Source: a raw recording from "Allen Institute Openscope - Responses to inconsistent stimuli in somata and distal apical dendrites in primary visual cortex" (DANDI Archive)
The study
Mice were habituated to head-fixation on a running disc and to repeating, consistent visual sequences. Inconsistent events were then introduced over several imaging sessions. Each mouse was imaged in one of four planes (layer 2/3 or layer 5, cell bodies or distal apical dendrites) to ask how these compartments respond to pattern-violating stimuli and whether this changes with experience.

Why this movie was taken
It is one excerpt of many recordings, not chosen for its content. Awake female mouse 420011 (Rbp4-Cre_KL100;Camk2a-tTA;Ai93, 81 days old), session 3 of 3. Two-photon imaging of GCaMP6f (brighter when calcium rises) in layer 5 distal apical dendrites of primary visual cortex, 20 µm deep. Left: fluorescence, fixed contrast. Right: dF/F against each pixel's median in this clip, 0% black to +53% white, dim pixels damped. 160 frames over 47.57 s, about 0.3 s each, every one averaging 9 raw frames; brief events are blurred. Motion-corrected by the authors, smoothed; 1.04 µm per pixel. Squares flow leftward (temporal to nasal) at 50 degrees/s throughout; 25% reverse from 14.6 to 16.6 s. Running speed is 0 cm/s; mean pupil diameter is 0.36–0.48 mm, largest at 14–20 s.

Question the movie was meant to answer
Does dendritic calcium change during the clip, where and when, and does any change relate to the inconsistent flow?

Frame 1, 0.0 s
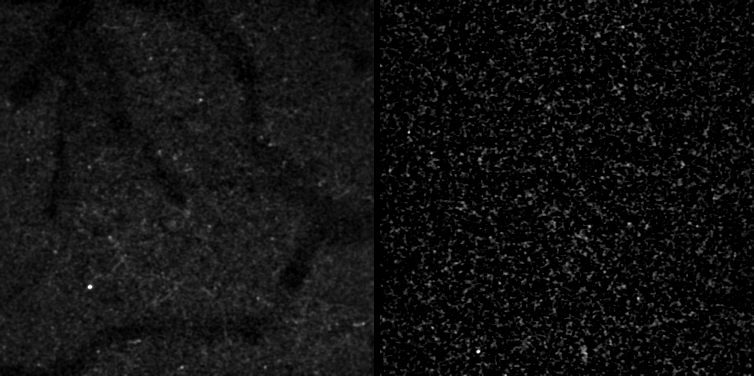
The distal apical tufts of layer 5 pyramidal neurons fill this plane, 20 µm below the pia in layer 1, hundreds of micrometres above their cell bodies. Resting GCaMP6f outlines a few thin dendritic segments and many puncta, which are probably dendrites crossing the plane or spines. Pial and penetrating vessels carry no indicator and block light, so they run through the neuropil as dark branching bands.

In other work, these tufts receive feedback from higher areas and thalamus, while the somata and basal dendrites receive more of the feedforward drive. Strong tuft input, or backpropagating spikes that meet it, can open NMDA receptors and voltage-gated calcium channels, lighting a branch or a whole tuft for hundreds of milliseconds or more. The reversal of a quarter of the squares at 14.6 s tests whether such signals report a violated expectation, although the pupil is also largest around then, so arousal could contribute.

For now the tufts look mostly quiet under consistent flow in a stationary mouse. The dF/F shows pixel-scale speckle, mostly photon noise, with a few brighter points but no clearly continuous active branch. The brightest spot in fluorescence could be a compact, indicator-rich structure; brightness alone does not show activity.

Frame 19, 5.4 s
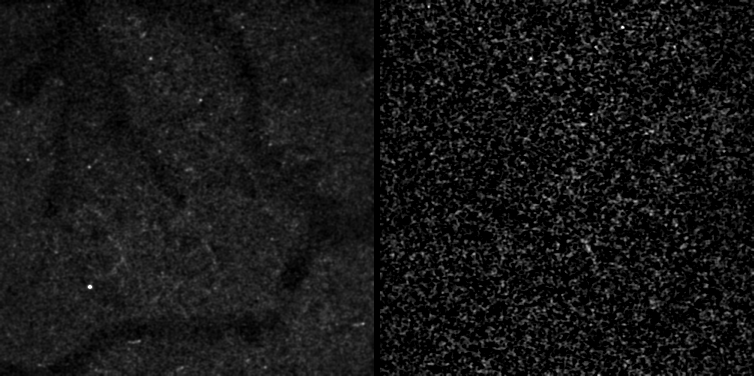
The tufts give only sparse, local calcium signals under consistent flow. One short oblique dendritic segment in the central neuropil, left of the thick vessel, shows as a thin line in both fluorescence and dF/F. It was also raised in several frames between 1.2 and 2.4 s and was weaker in between, so it probably had at least two brief calcium transients, each confined to a short stretch of branch. Local synaptic input or an NMDA-receptor event could do this. A whole-cell spike might also, if most of its tuft lies outside this thin plane.

A punctum in the upper neuropil brightens at 2.1–2.7 s, dims, then returns at 4.2 s and stays raised through 5.4 s. It could be an active spine or a crossing dendrite with repeated calcium entry. The denser dF/F speckle now is no tuft-wide response: the dark vessels, which hold no indicator, brighten too, so most of it is not calcium in these dendrites.

The brightest spot saturates the display, so its lack of dF/F says nothing about its calcium. These signals precede the reversal, so they set a spontaneous or flow-driven baseline.

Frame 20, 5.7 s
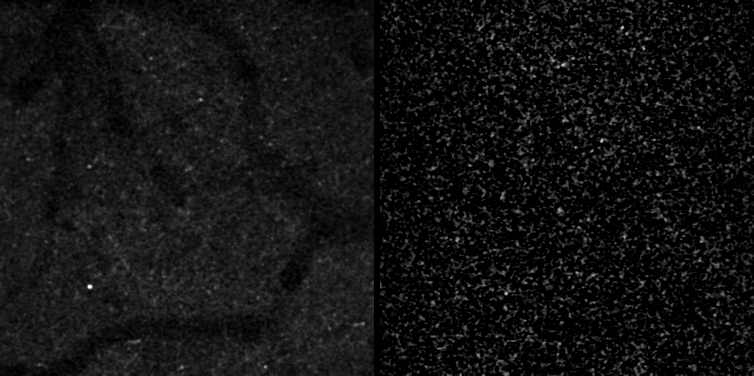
The short active dendritic segment has returned to baseline: its thin line, clear at 5.4 s, is no longer distinguishable in dF/F 0.3 s later. Once calcium channels or NMDA receptors close, pumps and buffers clear calcium from a thin dendrite quickly, and GCaMP6f is fast enough to follow much of that fall, so this suits the end of a brief local transient better than a sustained plateau.

The upper punctum also dims, after staying raised for over a second. Two separate structures fading together could reflect shared input ending, though one coincidence in sparse, noisy signals is weak evidence for it.

A few other compact points appear in dF/F, but in one frame they cannot be told from noise. The sparser speckle gives no evidence of a tuft-wide response. Flow remains consistent, so this is still baseline.

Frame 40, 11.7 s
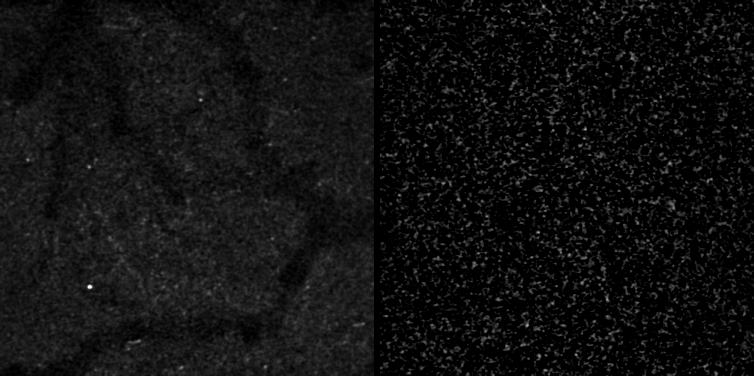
About eight separate points in the tufts flash together at 9.3 s, the most synchronous event so far, under consistent flow. They form a loose column through the upper and central neuropil, with two more just left and right of the upper right vessel. All but one are lost by 9.6 s, and the one that lasts, in the upper neuropil, fades by 9.9 s. Pieces of one cell's tuft crossing the plane would light together like this after a widespread tuft event or a whole-cell spike, and spines sharing input could too. No branch lights up along its length, and neither the short oblique segment nor the earlier upper punctum shows a clear renewed rise.

The diffuse dF/F background is densest around 7.8–8.7 s and sparser from 9.6 s onward. The neuropil signal relative to the vessels falls by roughly 8% between 8.7 and 11.4 s, so unresolved dendrites probably lost a little calcium, but the faster fluctuations also appear inside the vessels and cannot be in-plane calcium.

The thin segments below the lower vessel remain visible without matching dF/F, so they probably report resting indicator. The reversal approaches from a low baseline.

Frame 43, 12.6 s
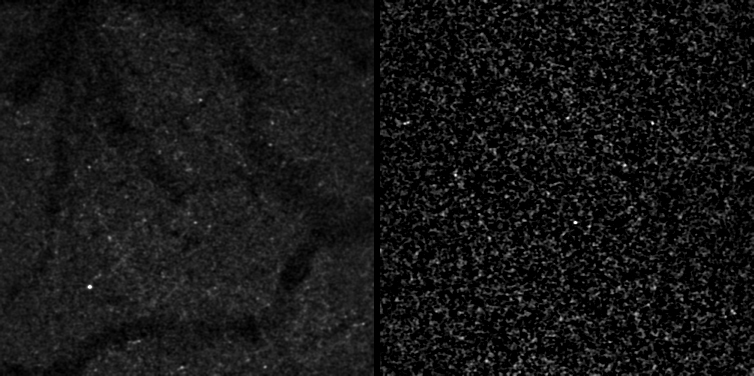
The tufts step into a brighter state at 12.6 s. Neuropil fluorescence, measured against the indicator-free vessels, rises by about 8% within 0.3 s across the field, while separate points in the upper and central neuropil stand out in dF/F. The central one and the upper one beside the vessel also appear as fresh puncta in fluorescence, and none extends into a branch.

Calcium entry into many dendrites at once, too small to resolve one by one, would raise the whole neuropil like this, with the puncta as the most active spines or crossing dendrites. A focus shift fits less well: it should dim some structures as it brightens others, yet the thin resting segments near the lower vessel and right margin do not change beyond noise and the vessels keep their outlines. Part of the denser dF/F is a field-wide offset that also brightens the vessels, so dF/F density alone overstates the rise.

Flow is still consistent, so the reversal cannot have started it. A shared drive such as a change in arousal is a plausible cause, although pupil diameter, averaged over 12–14 s, is not yet raised.

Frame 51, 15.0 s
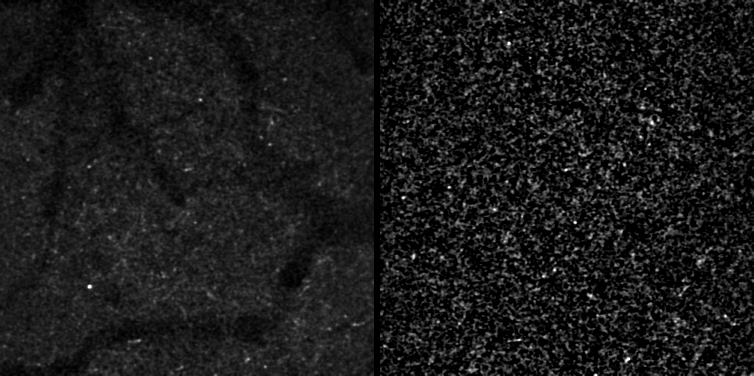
A layer 5 tuft branch produces the clearest calcium transient so far, before the violation and within the brighter state that began at 12.6 s. By 13.5 s an oblique dendrite at the right margin, below the right-hand vessel, is bright along tens of micrometres in both fluorescence and dF/F. It weakens at 13.8 and 14.1 s and is gone by 14.4 s, a graded decay that fits calcium clearance. In other work on layer 5 cells in this area, fewer than 3% of tuft transients were confined to one branch (PMC6974354), so a widespread tuft event seen in one in-plane branch is more likely than a purely local spike.

Many other sites join in. Six to twelve points stand out per frame from 12.9 to 14.4 s, against mostly none to three before; they include a cluster beside the upper right vessel and a point near the lower right margin. A short central segment peaks at 14.4–14.7 s, mostly before the reversal, and is already halving at 15.0 s.

About 0.4 s into the reversal, whole-field fluorescence is 15% above its usual level. Roughly 9% follows the neuropil and was mostly present beforehand; the rest also brightens the vessels. The pupil now enters its large phase, so arousal could drive this state.

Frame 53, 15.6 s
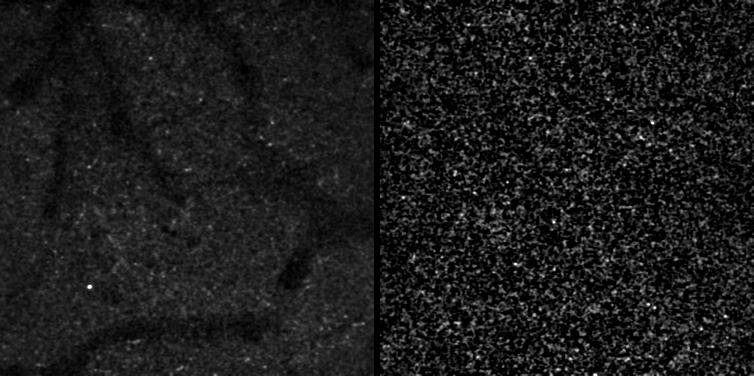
The tufts stay in their brighter state about 1 s into the reversal. Neuropil signal holds about 10% above its usual level from 15.0 to 15.6 s, the highest so far, and it is raised across the field rather than in one patch. It was already up by 7–9% from 13.5 s, so the reversal met an ongoing rise and added a few percent at most. Weak calcium entry into many unresolved dendrites, driven by arousal, feedback or both, could sustain it.

Locally, the short central segment that peaked before the reversal has faded by 15.3 s. One compact point in the cluster beside the upper right vessel stays raised, at about the same strength as before the reversal, and so does a point near the lower right margin. These are probably spines or crossing dendrites with continuing calcium entry. No branch lights up along its length as the right-margin dendrite did at 13.5 s.

The denser dF/F in the left-central neuropil at 15.6 s sits within this general rise. Part of the extra density is a field-wide offset that also brightens the vessels, so the calcium change is smaller than it looks.

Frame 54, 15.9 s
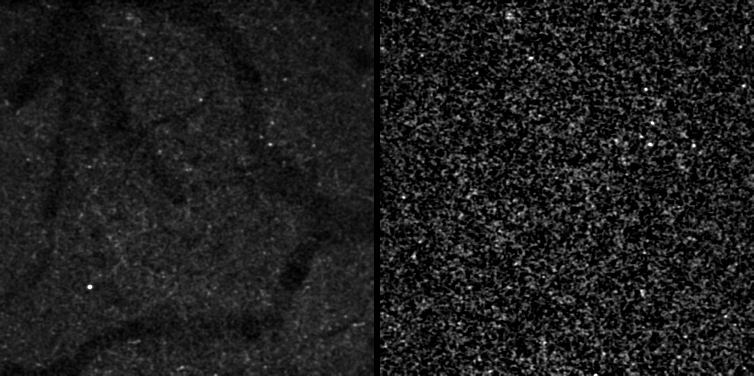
The tufts reach their highest overall fluorescence so far about 1.3 s into the reversal. The whole field is about 21% above its usual level, but only about half of that, some 11%, follows the neuropil; the rest brightens the empty vessels as well and so is not calcium in these dendrites. The neuropil part is barely higher than at 15.0–15.6 s, so this is a plateau of the state that began before the reversal, not a separate surge.

Several compact sites rise on top of it. Beside the upper right vessel, the point that stayed raised through 15.6 s is still up, a second just below it brightens, and a third to its right appears. A punctum in the upper neuropil is also climbing. All show in both dF/F and fluorescence, and the resting structures around them do not dim, so calcium entry into spines or crossing dendrites is likelier than refocusing. Feedback evoked by the altered flow could drive them, as could the arousal that the large pupil suggests.

No branch lights up along its length. A single trial with a rise already under way cannot assign these changes to the violation.

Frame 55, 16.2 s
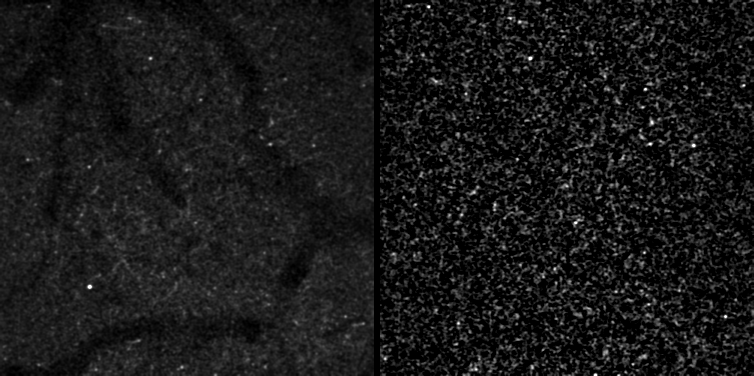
The tufts remain in their brighter state about 1.6 s into the reversal. Whole-field fluorescence falls from its 15.9 s high, but the neuropil part is still about 9% up; most of the drop is a field-wide offset that dims the vessels too. The thinner dF/F background therefore does not show the calcium state ending.

Compact sites continue to change. Beside the upper right vessel, the site to the right of the cluster strengthens for a second frame, so brief calcium entry into a spine or crossing dendrite is plausible there. Within the cluster, one site weakens while the site just above it stays up. A punctum in the upper neuropil that had been climbing since 15.6 s brightens further, and the short central spot that peaked at 14.4–14.7 s flickers up again. Both also show in fluorescence. Their separate time courses suit individual spines or crossing dendrites better than one shared event.

There is still no branch-length event. The sites that started before the reversal remain active alongside ones that rose during it, so violation-evoked input and arousal cannot be separated here.

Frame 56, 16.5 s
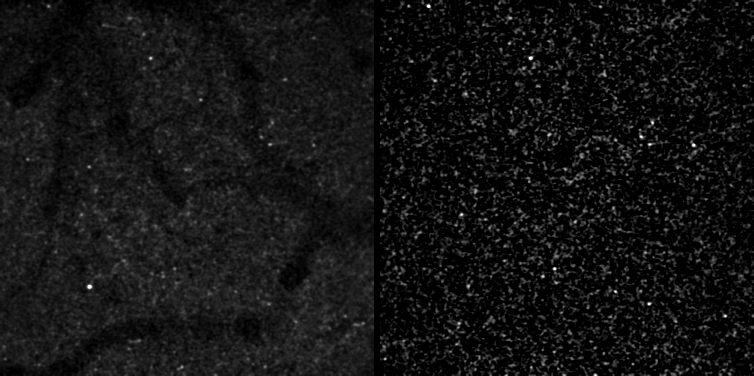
The tufts approach the end of the reversal still in their brighter state, although the dF/F background has thinned sharply. Whole-field fluorescence is back at its usual level, but the indicator-free vessels have darkened most, so a field-wide offset has dropped. Neuropil signal relative to the vessels remains about 8% up, close to where it stood just before the reversal. A calcium fall would not darken empty vessels, so the visible collapse is not the tufts switching off.

The compact sites agree with this. The site to the right of the cluster beside the upper right vessel stays raised through this third frame, as do two sites within the cluster, while another there brightens. The upper-neuropil punctum also holds its level. Their persistence keeps local calcium entry plausible in spines or crossing dendrites. The short central spot fades, and a few new points appear above the lower vessel, two with faint matching fluorescence.

No branch lights up along its length. The reversal therefore ends with the same elevated neuropil and scattered active sites that preceded it.

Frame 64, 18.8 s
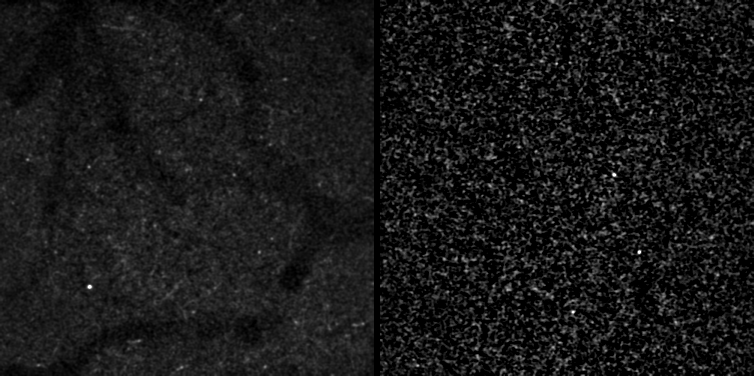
The tufts' brighter state outlasts the reversal and then winds down. Neuropil signal stays about 7–8% up until 17.4 s, falls to about 3% by 18.0 s and is near its usual level by 18.8 s, without a branch-length event. A state that began 2 s before the altered flow and ended about 1 s after it, while the pupil was large, fits an arousal-linked drive better than a response to the violation alone. In other work, noradrenergic input to cortex precedes pupil dilation by about 1 s in still mice (PMC5105162).

The local signals near the upper right vessel fade with it. The site to the right of the cluster is last clear at 17.1 s and the cluster at 17.7 s. A point near the lower right margin, raised since 12.9 s, is also lost after 18.0 s.

Two new puncta, one left of the right-hand vessel and one above and left of its lower lumen, are bright at 18.5 and 18.8 s in both fluorescence and dF/F. They could be active spines or crossing dendrites, but starting almost 2 s after the reversal ended makes them poor candidates for a direct violation response. The thick dF/F at 18.8 s is mostly a field-wide offset that also brightens the vessels.

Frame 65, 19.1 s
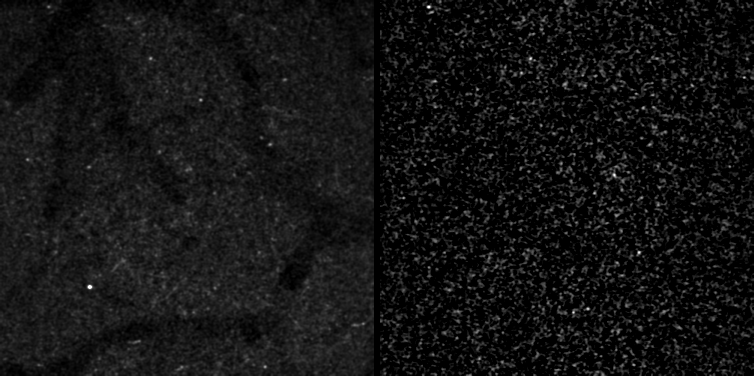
The two puncta near the right-hand vessel are losing their signal together. Both stay above the speckle in dF/F but are weaker than at 18.8 s, and in fluorescence they nearly merge with the neuropil. A partial fall within 0.3 s suits calcium clearance from spines or thin crossing dendrites after a brief event, as GCaMP6f can follow that. A punctum near the top margin and one in the upper neuropil brighten in both fluorescence and dF/F; both sites had also been active around 16.5 s, so they are probably spines or crossing dendrites recruited again.

The diffuse dF/F thins sharply, but the vessels darken with it, so mainly a field-wide offset has gone. Neuropil signal relative to the vessels is within about 1% of its usual level: the brighter state that spanned the reversal is over.

No branch-length or tuft-wide rise follows, about 2.5 s after the reversal ended and with the pupil still large, so there is no sign of a delayed, widespread violation response.

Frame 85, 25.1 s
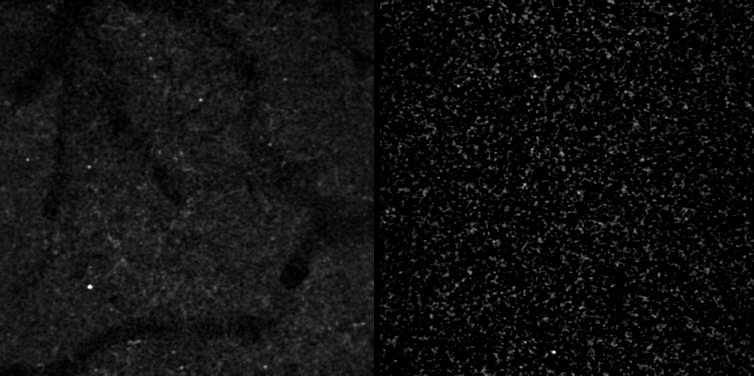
A brief calcium event lights two short dendritic pieces together at 22.4 s, under consistent flow and about 6 s after the reversal ended. Just right of the upper right vessel, a segment about 10 µm long with a punctum beside it, and a second short segment at the top margin, are bright in dF/F for one frame and largely gone by 22.7 s. Simultaneous onset suggests two pieces of one tuft crossing the plane, perhaps during a wider tuft event.

Otherwise the tufts are quiet. The two puncta near the right-hand vessel are indistinguishable by 20.0 s, completing their decline. A different site beside the upper right part of that vessel brightens at 20.0 s and is lost by 21.2 s.

At 23.9–24.2 s a punctum and a short oblique segment rise in the upper neuropil. The segment is gone by 25.1 s while the punctum persists, weaker. Both sites had flashed together at 9.3 s, so they probably share a cell or an input, with calcium clearing more slowly at the punctum.

The diffuse dF/F thickens at 21.2 and 24.2 s, but neuropil signal relative to the vessels stays within about 2% of its usual level at both times, so no shared calcium rise is needed.

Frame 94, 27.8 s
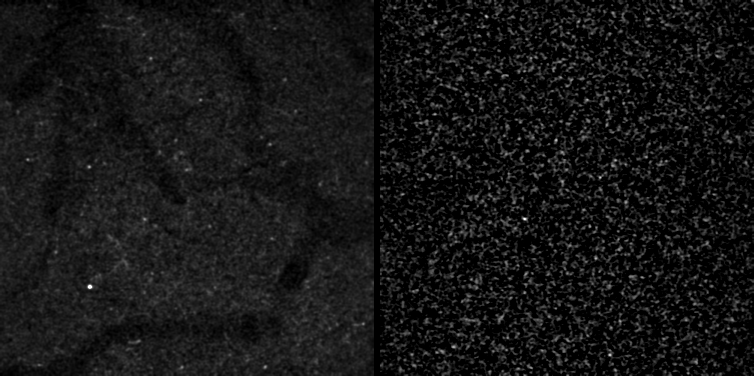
The tufts still give only brief, scattered local signals under consistent flow. The upper-neuropil punctum from 25.1 s is lost by 25.7 s, completing its decline. At 26.3 s a short oblique segment just above the lower vessel stands out in both fluorescence and dF/F, then is gone by 26.9 s, probably a brief calcium transient in a short stretch of dendrite. A punctum in the lower central neuropil peaks at 26.9 s and is only faintly raised at 27.5 s, while a different site above it rises at 27.8 s with matching fluorescence. These are probably separate spines or crossing dendrites, as their signals do not coincide.

The diffuse dF/F rises from sparse at 25.7 s to dense at 27.8 s, without resolvable branches. The indicator-free vessels brighten along with the neuropil, whose signal relative to them is at its usual level at 27.8 s, so this is mostly a field-wide offset rather than calcium entering the tufts.

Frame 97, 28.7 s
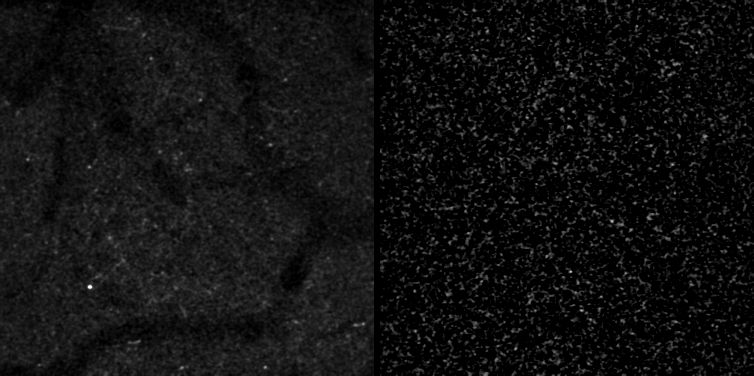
Several separate spots in the tufts brighten together at 28.1 s, and all fade within about 0.6 s under unchanged consistent flow. Puncta in the upper neuropil and near the top margin, and one in the central neuropil, rise in both dF/F and fluorescence, while a thin short segment between them shows in dF/F. The segment and most upper puncta are gone by 28.4 s. The central punctum and one upper punctum weaken but persist, then are lost by 28.7 s. This stepwise fall fits brief calcium entry into spines or crossing dendrites, perhaps through shared input or one cell's spike reaching several in-plane pieces of its tuft.

The diffuse dF/F drops as the puncta appear, so they do not belong to a general rise, and the vessels show no change beyond noise that would point to refocusing. Such synchrony 11 s after the reversal ended shows that coincident local signals need no violation.

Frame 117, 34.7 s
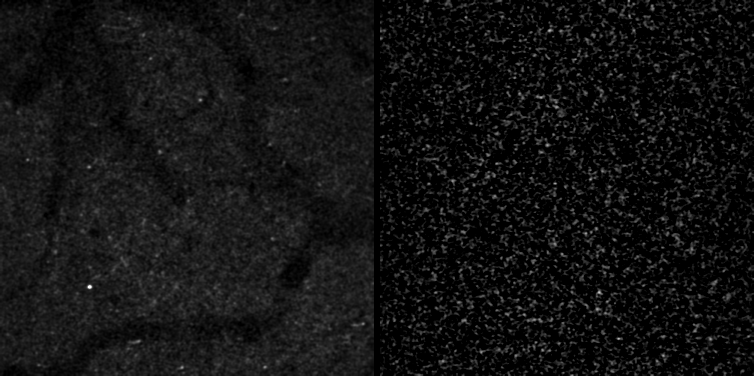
A single compact site in the tufts gives one of the strongest local signals so far under consistent flow. The punctum between the central and upper right vessels that lit at 28.1 s fires again, much more strongly, at 29.3 and 29.6 s in both dF/F and fluorescence. It stays weakly raised until 30.2 s and is lost by 30.8 s. Repeated activity at one fixed point suggests a real spine, crossing dendrite or labelled axonal bouton, since layer 5 axons can reach layer 1, rather than noise or a chance focus change. A weaker punctum beside the upper right vessel joins it at 29.6 s. A short central site, raised from 29.0 to 30.2 s, is the spot that peaked just before the reversal. No branch joins these sites.

A small patch at the lower right margin flashes at 32.0 s, and the lower central site from 27.8 s rises again at 32.3–32.6 s and is gone by 33.8 s. Both are probably short local calcium transients.

The diffuse dF/F is sparse at 29.0–29.6 s and denser around 34.4 s, but neuropil signal relative to the vessels changes by only a few percent. No tuft-wide rise follows.

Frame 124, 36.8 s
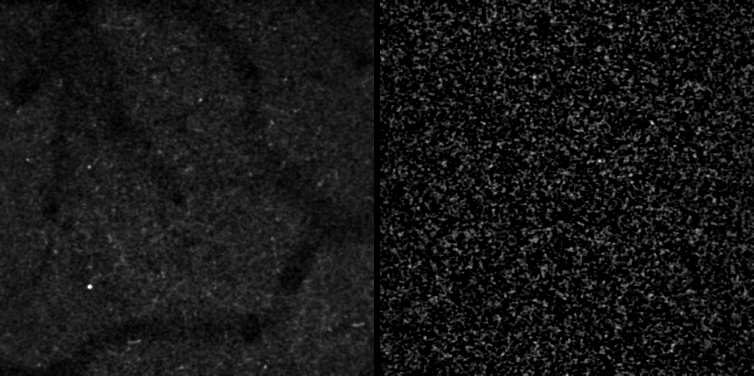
A layer 5 tuft branch fires the clearest branch-length calcium event since 13.5 s, again under consistent flow and about 20 s after the reversal ended. At 36.2 s spots brighten faintly along an oblique dendrite just right of the upper right vessel. By 36.5 s they have joined into a bright line tens of micrometres long in both fluorescence and dF/F, with one more spot in line across the vessel, probably the same branch partly shaded by it. By 36.8 s the line is gone, leaving only a point just below its course. The spot across the vessel and one on the line had also flashed in the group of points at 9.3 s, so this dendrite was probably active then too.

A local dendritic spike could produce this, as could a whole-cell spike seen in one in-plane branch. Its loss is faster than at 13.5 s, which suits a briefer event. The diffuse dF/F thins at 35.3–35.9 s, thickens by 36.2 s and is densest at 36.8 s, when the branch is already dark; the vessels brighten with it, so it is not a calcium signal that accompanies the branch. Branch-length transients therefore need no violation.

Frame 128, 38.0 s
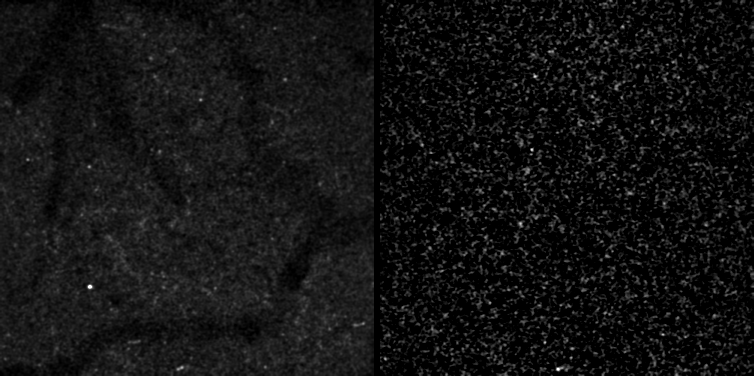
A short stretch of dendrite near the lower edge, below the lower vessel, now carries the strongest local signal, with no tuft-wide rise. Its site is faintly raised at 37.1 s, and by 38.0 s it is a compact, slightly elongated bright segment in both fluorescence and dF/F. This probably reports calcium entry into a small piece of branch, though edge motion or refocusing could contribute.

Beside the upper right vessel, a point near the branch that lit at 36.5 s is raised through 37.1 s, strengthens at 37.4 s with matching fluorescence, and is lost by 37.7 s. Its rise after the branch went dark suggests separate local input or a neighbouring process rather than simple lingering calcium. A few puncta in the upper and central neuropil stand out at 38.0 s, probably spines or crossing dendrites.

The diffuse dF/F falls from 37.4 to 38.0 s, most clearly in the central and lower neuropil, so these signals are not part of a shared rise. Flow remains consistent.

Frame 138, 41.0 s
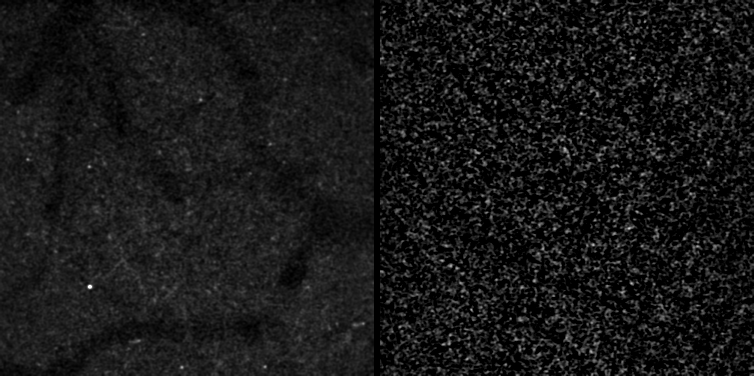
The short dendritic stretch near the lower edge has returned to baseline, ending a brief local calcium transient. Its dF/F is gone by 38.6 s, yet a faint resting punctum remains at its site in fluorescence through 41.0 s. The structure therefore probably stayed near the plane while its calcium fell, which makes refocusing a less likely explanation for the whole signal. A punctum in the left-central neuropil at 38.6 s is lost by 38.9 s, and could be a spine, a crossing dendrite or noise.

The tufts then stay quiet, with no branch-length event. The diffuse dF/F is low at 38.6–38.9 s, rises at 39.5 s, falls by 40.1 s and becomes very dense at 41.0 s. This last rise is not calcium in the tufts: the indicator-free vessels brighten as much as the tissue, and neuropil signal relative to them is slightly below its usual level. Out-of-focus fluorescence, stray light or the detector could add such an offset. A thin oblique process near the steady brightest spot shows in fluorescence with little matching dF/F, so it probably reports resting indicator. Flow remains consistent.

